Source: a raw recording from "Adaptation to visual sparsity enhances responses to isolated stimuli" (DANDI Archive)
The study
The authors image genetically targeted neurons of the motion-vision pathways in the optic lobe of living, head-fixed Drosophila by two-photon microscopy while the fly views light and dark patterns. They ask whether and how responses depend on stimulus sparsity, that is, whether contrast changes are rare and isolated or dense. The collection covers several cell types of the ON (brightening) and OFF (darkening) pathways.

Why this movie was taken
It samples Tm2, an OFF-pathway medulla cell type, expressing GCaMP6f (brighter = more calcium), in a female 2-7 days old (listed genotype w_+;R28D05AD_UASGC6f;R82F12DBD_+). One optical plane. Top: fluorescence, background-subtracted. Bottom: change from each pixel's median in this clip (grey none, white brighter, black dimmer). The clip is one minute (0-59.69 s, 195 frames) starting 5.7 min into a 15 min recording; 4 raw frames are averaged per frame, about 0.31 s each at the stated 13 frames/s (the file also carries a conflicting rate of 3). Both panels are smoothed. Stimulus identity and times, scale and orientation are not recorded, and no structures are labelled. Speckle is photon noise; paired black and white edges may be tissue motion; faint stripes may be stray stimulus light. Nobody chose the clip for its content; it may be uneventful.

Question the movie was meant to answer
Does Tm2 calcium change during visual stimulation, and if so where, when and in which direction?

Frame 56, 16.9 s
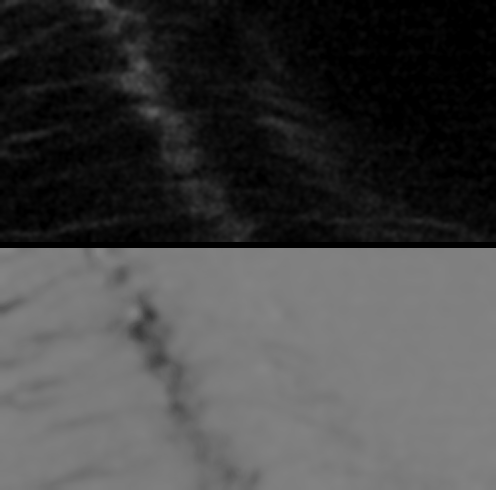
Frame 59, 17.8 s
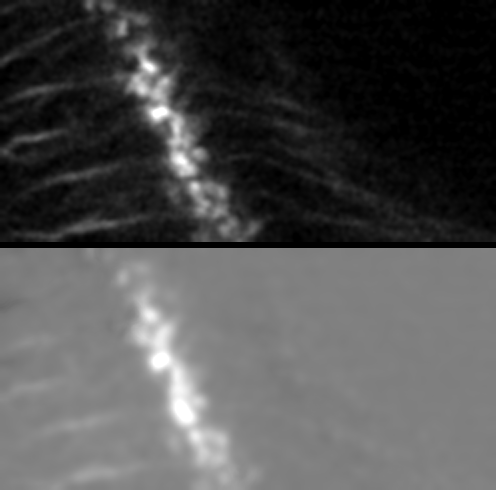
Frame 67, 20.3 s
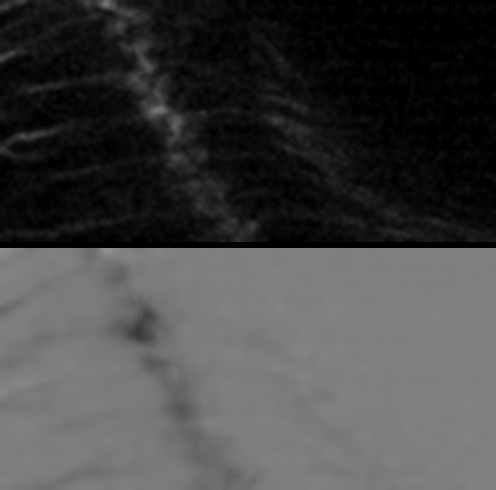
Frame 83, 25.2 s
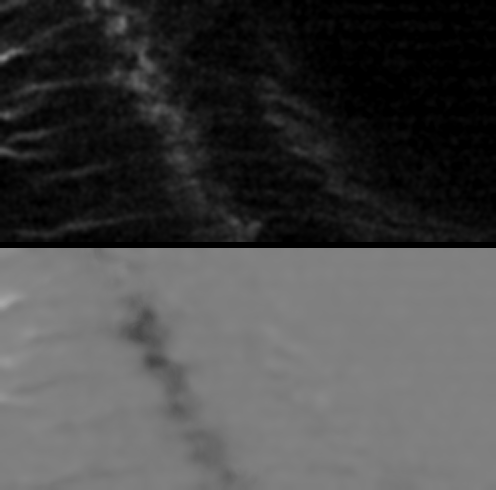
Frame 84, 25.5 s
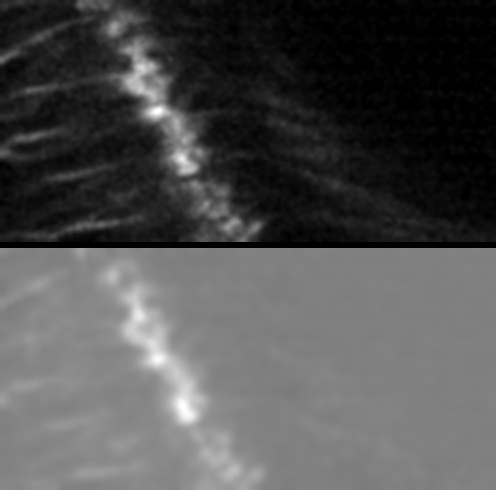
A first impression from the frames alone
The order of Tm2 activation along the columnar map reverses between active periods separated by pauses. Frames: the lower arbors rise one or two frames before the topmost up to about 20 s. The topmost arbors and neurite ends lead from about 27 to 51 s, and the lower arbors lead again at 54.8 s. At 15.1 and 44.0 s opposite ends of the band hold opposite signs, which uniform brightness or focus changes would not give. Established: Tm2 is columnar and retinotopic. Inference: dark contrast sweeps the visual field in one direction and then the other. Within trains of about 0.6 s period, two-frame sampling could fake a reversed order, but the isolated bursts after quiet spells escape most of that aliasing. This is expected of a retinotopic OFF cell, but it gives an internal readout of an unrecorded stimulus.

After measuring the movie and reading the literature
Calcium sweep across Tm2 columns flips direction
In one fly's visual system, a row of dark-sensing Tm2 cells lights up from one end to the other for about 20 seconds, then more weakly in the opposite order for about 30 seconds, then in the first order again, as patterns moving one way and then the other would produce, though what the fly saw was not recorded.

Untested first: no stimulus log exists, so motion as the cause cannot be checked, nor whether the pattern was dark. Scan direction is also unrecorded, so speeds in the two directions cannot be compared.

Seen: Tm2 cells sit one per column, and neighbouring columns look at neighbouring points (established). I split the main band into six bins and cross-correlated calcium along it. In frames 1-77 the lower end leads the upper by 1.0 averaged frame (~0.31 s); in 78-176 the upper end leads by 0.56; in 177-195 the lower leads again by 0.87. All 18 bouts carry the sign of their period, 6 of 6, 10 of 10 and 2 of 2, though I set bout limits by hand. In fixed 10-frame windows 9 of 17 are bottom first and 7 of 17 top first beyond a quarter frame, 1 within it. Single onsets agree: at frame 50 the bottom is at 3.9 ΔF/F with the top at zero; at frame 153 the top is at 1.3 with the bottom at 0.1. The first two periods beat circular-shift nulls.

Could processing make it? Line scanning plus averaging can add up to a quarter frame of one sign. That cannot give both signs beyond the bound, but it could inflate one. The top-first order is the weaker: four of its windows are only 0.26-0.32, and inner bins give +0.14 to +0.24, inside the bound. Aliasing fails because opposite lags fit unequally; registration makes no difference. The clip was chosen without regard to content and covers only three periods.

Two other Tm2 flies show isolated events whose order alternates in 8 of 8 steps each. In rec_16123919 all 9 events exceed the bound; in rec_16123759 only 6 of 9 do, and inner bins are weaker in both. L5 shows both orders in four isolated events without alternating. Mi1 has 0 of 16 bottom-first windows.

Inferred: patterns moving one way and then the other, read out by a retinotopic map (~88%). Sequential static bars in opposite orders would look the same. I claim this for the three Tm2 flies counted only.

The source paper was not readable; the record does not mention order. Nearest opened is PMC8371135, which maps local OFF receptive fields and uses moving gratings; the passages read do not plot a sweep, so what remains new is this instance. It is expected biology, useful as an internal clue to stimulus direction, hence low interest.

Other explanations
(1) Line scanning and four-frame averaging: can add up to 1/4 frame of one fixed sign, so could by itself produce weak top-first lags if the scan runs bottom to top, but not -1.02, nor both signs beyond the bound, nor frame 153, where the top bin is at 72% of its next-frame value with the bottom at about 3%. As sole cause 2%. (2) Aliasing of trains: lags -1 and +1 should fit equally; they do not (0.93 and 0.17). 1%. (3) Tissue motion or focus: raw and registered agree, including in the two sister Tm2 movies. 1%. (4) Sequential non-moving stimuli in opposite order, or patterns of different shape or polarity with position-dependent latency: not excluded, cannot be told from motion without a stimulus log. 6%. (5) Circuit state or intrinsic waves altering the order: no evidence, not tested directly. 2%.

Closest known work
Nearest opened: PMC8371135 (passages): two-photon imaging of OFF-pathway cells including Tm2, with localised OFF receptive fields mapped with bars (shown there for Tm9 and Tm4) and moving gratings (Tm9, T5); same pathway and the mechanism behind an ordered sweep; differs in aligning or averaging per-cell responses and, in the passages read, not plotting order along the band. What is left as new is only this instance: order reversal in unlabelled raw clips of three Tm2 flies. PMC13211874 (passages): says lamina cells carry contrast information retinotopically to the medulla; no passage read shows the reversal. Not opened: PMC3466426 (blowfly medulla ensemble calcium imaging), PMC5582866, PMC6917495 (T4/T5).

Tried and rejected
Equal sweep speed in both directions after scan correction: withdrawn. Forward or time-reversed replay of one pattern between the two periods: best 0.52 forward, 0.30 reversed, no convincing match. Compartment delay between neurites and band: its sign flips with epoch. Saturation: at most 0.3% of pixels in any frame. L5 regular trains: lags -0.1 to -0.4, mostly inside the raster bound, not counted as reversal.

